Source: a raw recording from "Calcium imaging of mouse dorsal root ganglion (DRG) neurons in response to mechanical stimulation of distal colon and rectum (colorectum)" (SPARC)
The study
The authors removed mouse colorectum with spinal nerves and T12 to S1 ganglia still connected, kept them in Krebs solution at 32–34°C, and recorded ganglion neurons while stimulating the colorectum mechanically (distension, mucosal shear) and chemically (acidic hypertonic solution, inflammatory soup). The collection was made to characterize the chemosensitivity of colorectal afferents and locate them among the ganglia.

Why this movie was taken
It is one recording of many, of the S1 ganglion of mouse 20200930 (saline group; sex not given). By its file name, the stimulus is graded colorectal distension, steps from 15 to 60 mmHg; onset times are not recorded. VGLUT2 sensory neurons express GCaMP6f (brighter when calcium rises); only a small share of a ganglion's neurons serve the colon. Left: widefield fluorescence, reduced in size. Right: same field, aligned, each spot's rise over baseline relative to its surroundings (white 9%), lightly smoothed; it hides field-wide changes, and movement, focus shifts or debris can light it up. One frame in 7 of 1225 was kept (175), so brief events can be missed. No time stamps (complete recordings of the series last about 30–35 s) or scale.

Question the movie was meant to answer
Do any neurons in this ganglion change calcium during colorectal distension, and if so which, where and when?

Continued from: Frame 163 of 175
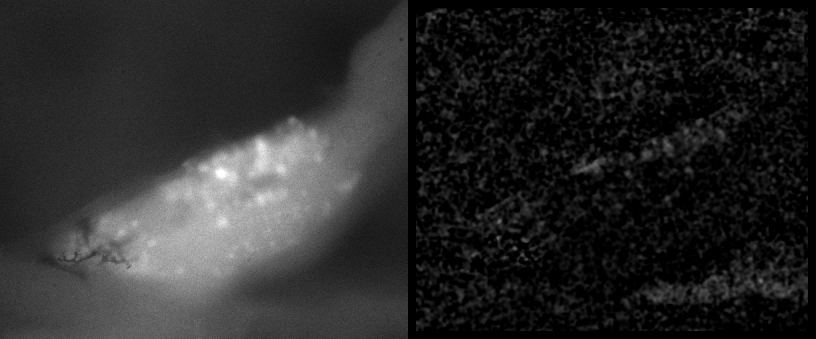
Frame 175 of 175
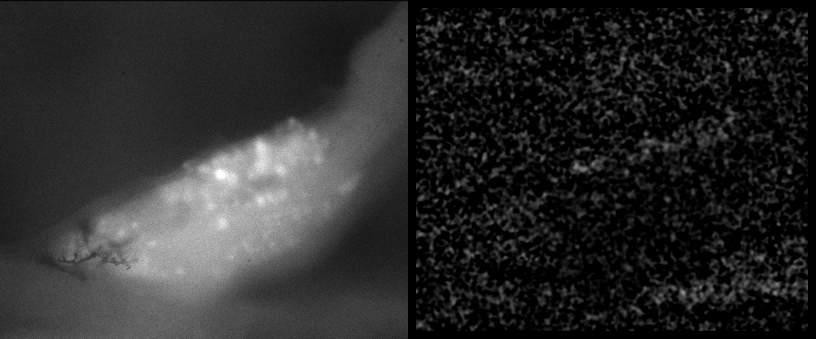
The ganglion ends the recording at rest, with its neurons showing no distinct calcium response. Over these last two seconds or so, the near-flank band and the haze beyond the far flank hold at about the same level. The slow creep I described last time has therefore levelled off, as expected if the tissue has nearly finished settling. The pigment outlines sink into coarser grain in the final frame, where noise rises across the whole field, so that is not a cellular change.

Both a fifth and a sixth pull would have been due by now, and neither came. This favours four discrete stimuli over a steady rhythm, plausibly the four distension steps, though that remains a guess.

Overall, the movie shows the ganglion being mechanically displaced, but no S1 neuron demonstrably recruited. Colonic afferents are few, and weak, deep or brief responses could have been missed between kept frames or masked during the pulls, so this does not show that distension-sensitive neurons are absent.

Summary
Sensory neurons in the S1 ganglion send axons to pelvic targets and the spinal cord. Colorectal stretch should depolarize colonic endings; if spikes reach the soma, calcium enters and GCaMP6f brightens in those few cells.

No such isolated rise appeared. Instead, the ganglion was displaced four times, starting around frames 8, 40, 73 and 105 (very roughly 1.5, 8, 14 and 20 s, if the recording has the usual length). Each displacement lasted about 24 kept frames, close to five seconds, with over a second at rest between them, and each was larger than the last, from about one soma diameter to nearly three. Near-flank somata dimmed at their centres and blurred in each pull, more so in the larger ones, while small far-flank somata sharpened, as a tilt through focus would produce; where single cells could be measured, their total light was nearly unchanged. After the last return, around frame 130 (about 25 s), the ganglion stayed put and its weak near-flank signal crept up, then levelled off. Four holds of growing size match the published 5 s steps at 15, 30, 45 and 60 mmHg [PMC6513768], and the same four displacements recur in a companion recording of this ganglion. The pulls were therefore probably distension tugging through the nerves.

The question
No neuron demonstrably changed its calcium during the recording, so I can name no responding cell, place or time. The movie answers only partly. Frame 1 shows several raised somata, but they recur as a group with the resting position. Frames 41, 75 and 113 show displacement-linked signals without an independent somatic transient; frame 175 shows a weak, shared near-flank signal at rest. A rise of about 5% lasting half a second in one focused soma should have stood out, and single somata do rise alone by that much in a recording of an L1 ganglion from the same series. The absence of a lingering response at frames 141 to 175 argues against strong, sustained firing in focused cells. Brief, deep or small responses could be missed, especially during pulls, and steady activity could be absorbed into the baseline. The method itself needs the ganglion to move less than a fraction of a soma diameter [PMC6513768], and here it moved further. S1 held only 8.3% of the colorectal afferents found in L5 to S1 in that work, so few were expected. Without a pressure trace, nothing can be firmly tied to distension.

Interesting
1. The ganglion shifts further with each pull, in nearly equal increments: the displacement in the fourth hold is about two and a half times the first. Graded distension may load the ganglion through its nerves, perhaps stretching neurons directly. I am confident of the displacement and its grading, and fairly confident of the cause. Synchronized pressure recording, with the nerve anchored, would test it.

2. After the last pull, near-flank somata and the haze beyond the far flank rise slowly together for several seconds. Viscoelastic relaxation is likelier than delayed calcium entry; my confidence is moderate. A calcium-insensitive red reference and focal stacks would separate them, and blocking spikes or removing external calcium would test activity.

3. Bright somata crowd along one flank throughout. This could reflect depth, sensor expression or real clustering of neuron types; I am sure of the pattern but not its cause. Volumetric imaging, high-potassium stimulation and marker staining, with retrograde labelling from the colon, would show whether colonic afferents lie there.

